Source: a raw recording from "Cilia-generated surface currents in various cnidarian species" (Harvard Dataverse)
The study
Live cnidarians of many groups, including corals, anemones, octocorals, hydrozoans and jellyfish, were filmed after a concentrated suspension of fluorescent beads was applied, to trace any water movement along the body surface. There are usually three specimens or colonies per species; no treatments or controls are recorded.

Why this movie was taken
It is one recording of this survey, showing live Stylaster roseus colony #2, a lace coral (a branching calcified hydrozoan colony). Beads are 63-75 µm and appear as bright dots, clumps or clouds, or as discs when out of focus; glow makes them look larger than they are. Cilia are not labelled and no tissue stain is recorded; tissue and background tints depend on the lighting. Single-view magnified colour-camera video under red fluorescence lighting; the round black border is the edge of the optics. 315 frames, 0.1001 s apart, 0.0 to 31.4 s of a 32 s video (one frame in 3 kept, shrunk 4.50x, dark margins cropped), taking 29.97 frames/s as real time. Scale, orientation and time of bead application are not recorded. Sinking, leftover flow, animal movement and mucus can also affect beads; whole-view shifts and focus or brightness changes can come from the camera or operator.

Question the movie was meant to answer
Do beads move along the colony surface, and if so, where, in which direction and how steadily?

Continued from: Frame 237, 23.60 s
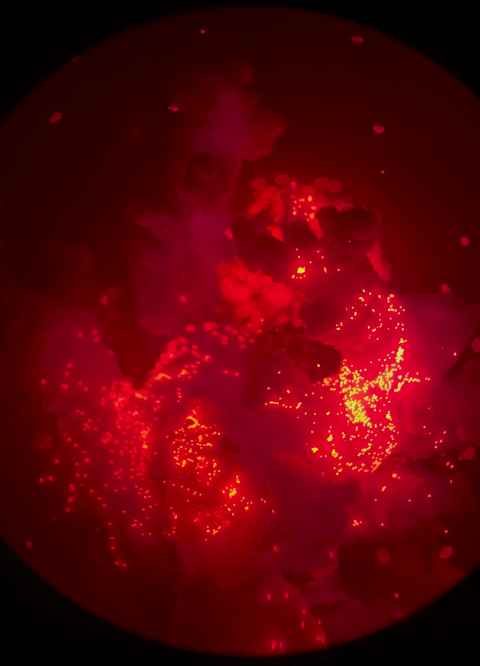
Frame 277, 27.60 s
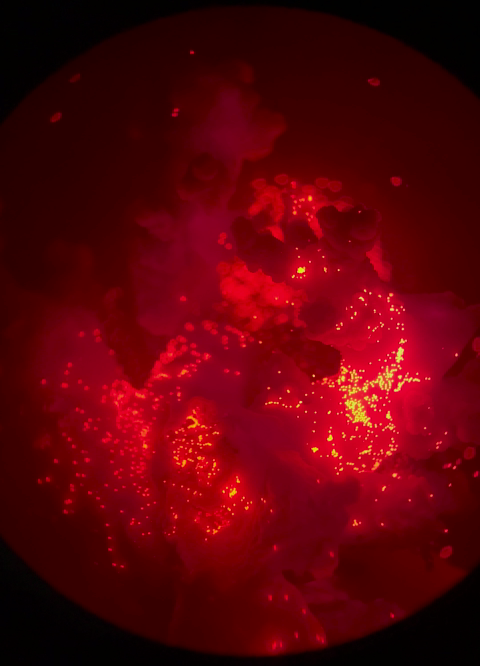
The colony surface still creeps its beads toward the branch margins at about a seventh of a bead width per second, with the directions unchanged. The inner-rim group on the lower right mass has now slowed as well, to less than half its earlier speed, and both rims keep losing beads while the core holds. The base deposit still does not move.

Over the central branches, several sharp beads come into view and travel together down toward the lower left branch, about ten times faster than the surface creep. They sway with the rocking water, so they are probably suspended in a weak current above the tissue and not carried by it. Their appearance in focus implies that they are also changing depth.

Right of the upright branch, the broader beads descend and drift outward at a nearly constant pace. The small sharp bead drifts inward over the dark outer lobe of the side branch, and its descent slows by about 40%, so it may be entering slower water near the branch. At the upright tip, two beads are again visible: one sways with the water and the other scarcely does. The pair had therefore been overlapping, with only one member held in place.

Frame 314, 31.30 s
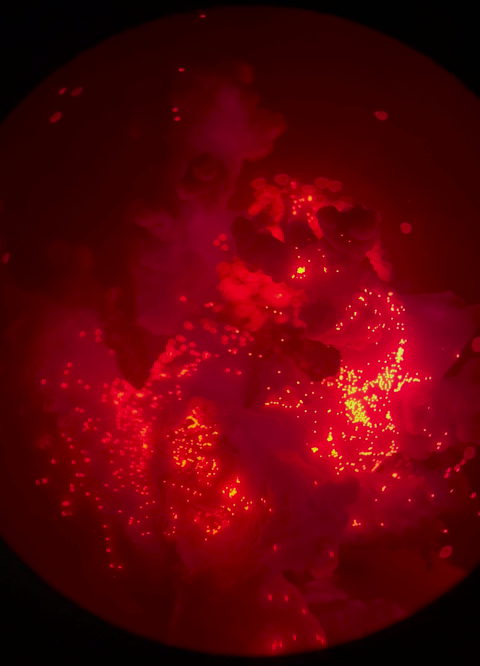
The colony ends with slow, directed bead creep still running along its lower branches. Beads on the lower right mass move toward its inner and outer rims, and those on the lower left branch move toward the notch and outward, at about an eighth to a sixth of a bead width per second. The core and base deposit stay still. Since 11.60 s the moving beads have kept nearly straight paths, many covering two to six bead widths, while the rims have lost roughly a third of their beads. This is sustained surface transport; whether cilia, mucus or slope drives it is not shown.

The loose group over the central branches keeps moving down toward the lower left branch, much faster than the creep. Right of the upright branch, two beads descend and drift outward, the lower about 1.4 times as fast. The small sharp bead slows further over the side-branch lobe and its path turns more sideways, as it might in slower water near tissue; its continued motion shows no sign of capture.

At the upright tip, the upper bead holds its place while the lower moves down about three bead widths and sways with the water. It is therefore loose or loosely tethered, and its motion does not report surface carriage.

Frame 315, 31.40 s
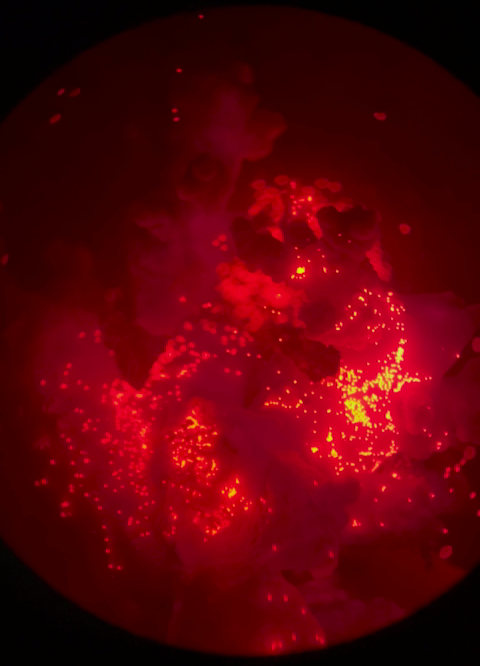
The coenosarc shows no measurable transport over this last 0.1 s, because its slow creep covers far less than a bead width in that time. The lower right mass, the central loads and the compact cluster below the side branch keep their bead arrangements.

Beads in open water above and on either side of the upright branch shift slightly toward the left, with little descent. They are probably in one phase of the rocking that has persisted at about 1.5 swings per second, now with a much smaller amplitude, so no fresh water nudge is needed. Attached deposits on the left branch and base also move a little in this last step as the view loses sharpness, so part of the shift belongs to the view. The upright-tip pair shifts with the same swing and adds nothing about surface carriage.

The recording therefore ends with the surface creep of the previous seconds as its evidence of transport by the colony, and this final moment neither supports nor weakens it.

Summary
Stylaster roseus is a colony of small polyps linked by a thin living coenosarc over a calcified skeleton. A probable delivery tool withdrew by 0.40 s, leaving dense beads on and around the lower branches. From about 3.1 to 4.4 s, handling jolted the colony as a unit. The water then rocked about 1.5 times per second, strongly until 7.6 s and ever more weakly to the end, while loose beads drifted down, probably sinking, through gentle circulation. From about 8 s, slow, directed creep of beads along the lower branches became visible. On the lower right mass, beads moved from the dense core toward the inner and outer rims; on the lower left branch, they moved toward the notch beside the upright branch and outward. Core and base beads stayed still. The rims lost about a third of their beads between 11.60 and 31.40 s while the core kept its own. Polyps were not resolved.

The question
Yes, beads move along the colony surface, but slowly and only in places. Speeds were about a quarter to a third of a bead width per second at 11.60-15.60 s and an eighth to a sixth by the end, roughly 25 falling to 10 µm/s if a bead is about 70 µm. Directions stayed constant and paths nearly straight, fanning from still zones toward branch margins. The creeping beads did not share the rocking of open-water beads, some moved opposite to their descent, and neighbours stayed fixed, so residual flow, handling and camera drift do not explain the creep well. The cause is not shown: cilia, a sliding mucus layer and gravity on sloping tissue all fit. Slowing, and speeds over ten times below ciliary flow near black corals [PMC13319206], argue against simple free ciliary flow, but large beads dragging on tissue would also be slow. The other two filmed colonies of this species show similar slow, patchy creep, with beads fanning toward margins most clearly in colony #3.

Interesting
First, the lower right mass clears from both rims while its core stays put, so transport diverges around a still zone. Cilia or mucus could drive opposite directions on either side; a convex surface shedding beads would look alike. Confidence is high in the pattern and low in the cause. Repeating it with the colony turned over, on living tissue and on bare skeleton, would separate tissue from slope.

Second, the creep slows by a third to a half in about 15 s. Mucus stiffening, beads catching on tissue or beads reaching flatter ground could explain it. Confidence is high in the slowing and low in the reason. Smaller tracers, a mucus stain and reversible ciliary arrest would test it.

Third, several beads over the central branches move together from about 24 s, some ten times faster than the creep, and sway with the water. They are probably suspended in a weak current above the tissue; outflow set up by the colony is possible. Confidence in a biological cause is low. Side-on imaging would show their distance from the surface.

